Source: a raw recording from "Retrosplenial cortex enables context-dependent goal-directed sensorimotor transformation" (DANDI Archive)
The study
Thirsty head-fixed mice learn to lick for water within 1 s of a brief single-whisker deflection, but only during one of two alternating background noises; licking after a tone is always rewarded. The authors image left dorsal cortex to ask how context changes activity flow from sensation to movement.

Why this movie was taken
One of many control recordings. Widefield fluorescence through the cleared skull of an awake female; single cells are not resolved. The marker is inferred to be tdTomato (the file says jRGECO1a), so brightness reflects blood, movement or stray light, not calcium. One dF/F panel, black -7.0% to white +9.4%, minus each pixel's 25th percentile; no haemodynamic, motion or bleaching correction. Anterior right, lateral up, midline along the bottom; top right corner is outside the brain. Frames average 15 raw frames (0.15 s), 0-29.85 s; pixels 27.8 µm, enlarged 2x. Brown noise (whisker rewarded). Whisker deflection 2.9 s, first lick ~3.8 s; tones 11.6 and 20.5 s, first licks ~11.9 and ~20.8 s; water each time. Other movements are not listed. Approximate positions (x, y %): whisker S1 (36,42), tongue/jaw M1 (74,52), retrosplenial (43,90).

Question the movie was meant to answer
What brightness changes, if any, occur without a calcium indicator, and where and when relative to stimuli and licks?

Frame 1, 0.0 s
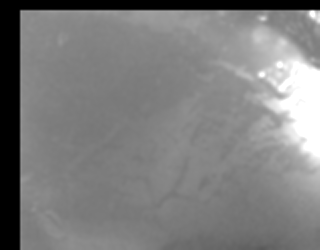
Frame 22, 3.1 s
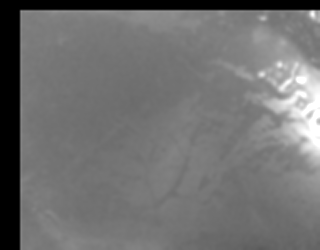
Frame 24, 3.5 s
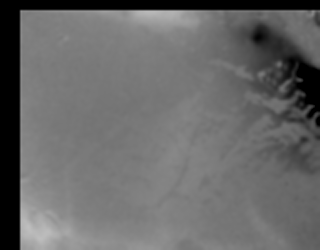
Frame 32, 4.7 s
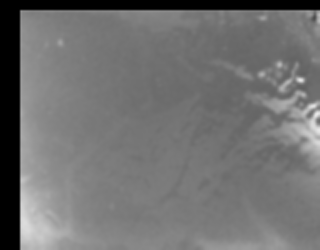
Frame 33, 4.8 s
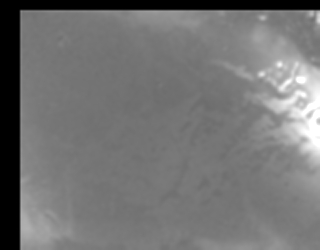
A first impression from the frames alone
Fine bright structures at the edge may be an imprint of the later 26.4 s shift, not tissue whose stability can be judged. Seen: in the close-ups, the two round dots that are bright before the shift lie at the same pixels as the two black dots after it, and parts of the oblique streak also turn dark in place. Known: a pixel that goes dark in the last 24 frames gets a lower 25th-percentile baseline, so it looks brighter in all earlier frames. Inference: the edge is in its dark state for very roughly a quarter of the movie, close to the percentile cut. A small change in rank could then move the baseline from the bright to the dark state, which would explain islands that stay bright relative to strips falling below the scale. Such a pattern is fixed to the camera. My repeated argument that 'fine structures stay in place', used against displacement before 26 s, is therefore weaker than the notes state. This assumes the percentile includes the displaced frames.

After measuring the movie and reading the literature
Bright edge dots are ghosts of later movement
Most of the fine bright dots and streaks at the front-outer edge of this one control movie are not evidence of still tissue: the image jumped roughly 0.1 mm near the end, and the per-pixel baseline, calculated over the whole clip, stamped that later picture onto the earlier frames.

One test could not be run: raw fluorescence is not available, so subpixel registration and a direct look for real bright spots are missing. Everything below concerns one movie.

In this mouse without a calcium indicator, the front-outer edge shows bright dots, a streak and a curved line that hold still for 26 s. Are they tissue, and so evidence that the brain held still? Mostly not.

The observation holds. Both named dots sit within a pixel of the black dots that follow a jump at about 26.3 s. Of 28 bright points in frame 78, 21 turn dark in place, against 29% by chance; 7 do not. The baseline includes the displaced frames. The edge is dark for 22-23% of the clip, close to the percentile cut, so pixels that go dark after the jump slip to a lower baseline and look bright earlier.

The cause was tested. With early fine detail blurred out and only the displaced frames kept, the percentile recreates a bright feature at 27 of 28 points (chance 35%), with overall correlation 0.87; without those frames almost nothing appears (SD 1.1 against 9.9). Transplanting them raised the match in 5 of 5 other movies, strongly in three (0.68-0.77) and weakly in two calcium movies (0.25-0.27). None of those five has a comparable lasting step: at most 0.10% against 1.10%.

Direction: vessels leave a white trace in place and a dark one 7-8 px towards lateral, roughly 0.1 mm. Assuming vessels are dark in raw fluorescence, the two named dots fit dark specks that moved the same way, so their early bright images mark where the specks would later be. This is inferred, and not general: of 100 black spots 46 have white only below, 15 only above. What moved is untested.

'Fine structures stay in place' therefore cannot exclude displacement. Dots away from the edge show slight motion before the jump: -2.4% of the final pattern at frame 85, about +2% near 149-152 and 167-170, 5.4% at 175, null SD 0.13%, not calibrated in pixels.

Against: the pattern weakens to half strength in some dark frames and follows edge brightness, and 6 of 28 points survive a percentile taken from frames 1-170. A minor real, F0-related or clipping component remains possible.

Could processing have produced it? Yes, that is the finding: the clip-wide percentile in the movie preparation did. Averaging 15 frames only blends the jump in frame 176; choosing an excerpt that contained the jump was necessary. The authors used another baseline. The nearest known case opened is ghosting in video background subtraction (PMC7472150). Nothing new biologically is left.

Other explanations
1. Real bright raw features (vessel, debris, bone or cement edge) as the main cause, about 4%. For: slope depends on edge level; 7 of 28 points are not dark after the jump, 6 of 28 survive the frames 1-170 percentile. Against: the synthetic movie without early detail reproduces 27 of 28; the pattern never inverts when the edge is dark; the two named dots have the polarity of dark specks. The decisive test, raw fluorescence, cannot be run here. It may explain the residual.
2. Imprint of the edge's repeated dark state without the late jump, under 1% as the main cause. For: residual SD 3.3 under the frames 1-170 percentile, some of it possibly from clipping. Against: synthetic SD is 1.1 without the displaced frames.
3. The authors' session-wide 5th-percentile F0 carrying its own imprint, under 1% as the main cause; not testable without raw data, and not needed.
4. Compression or display contrast: rejected, since the pattern is locked to the position of the displaced frames and can be transplanted.

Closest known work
PMC7472150 (opened, passages), the nearest: background-subtraction 'ghosts' in video, where an object held in the background model moves off and leaves a false stationary region. Same: false image from a background that mixes two positions. Differs: the imprint here comes from a later position, through a percentile near its rank cut, in brain dF/F. What is left is one instance of a known kind of artefact in this movie preparation.
PMC8032960 (not opened, abstract opening): F0 choice changes interpretation of calcium data; no spatial imprint.
PMC12119086 (not opened, abstract opening): haemodynamic occlusion with GFP; no displacement ghost.
PMC13313688 (source, opened): same recordings, different baseline, does not report it in the passages read.

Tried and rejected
- Vanishing after rebaselining was judged insufficient alone, because any fixed offset would vanish; hence the synthetic, shifted and transplanted tests.
- Judging 'no jump elsewhere' by eye and whole-frame difference was rejected: that number is larger in the other movies. Replaced by the lasting-step detector in % dF/F.
- Whole-field displacement projection was set aside because haemodynamic vessels leak in; replaced by dot pairs with rotated-patch nulls.
- Nearest black-white pairing over 150 spots gave mixed direction (60% white below); the stricter vertical pairing gives 46 against 15 of 100.
- Coefficients were not converted to pixels: the relation is not linear and values are clipped.
- Subpixel registration on raw fluorescence, proposed by the first reader, could not be run: no raw frames.

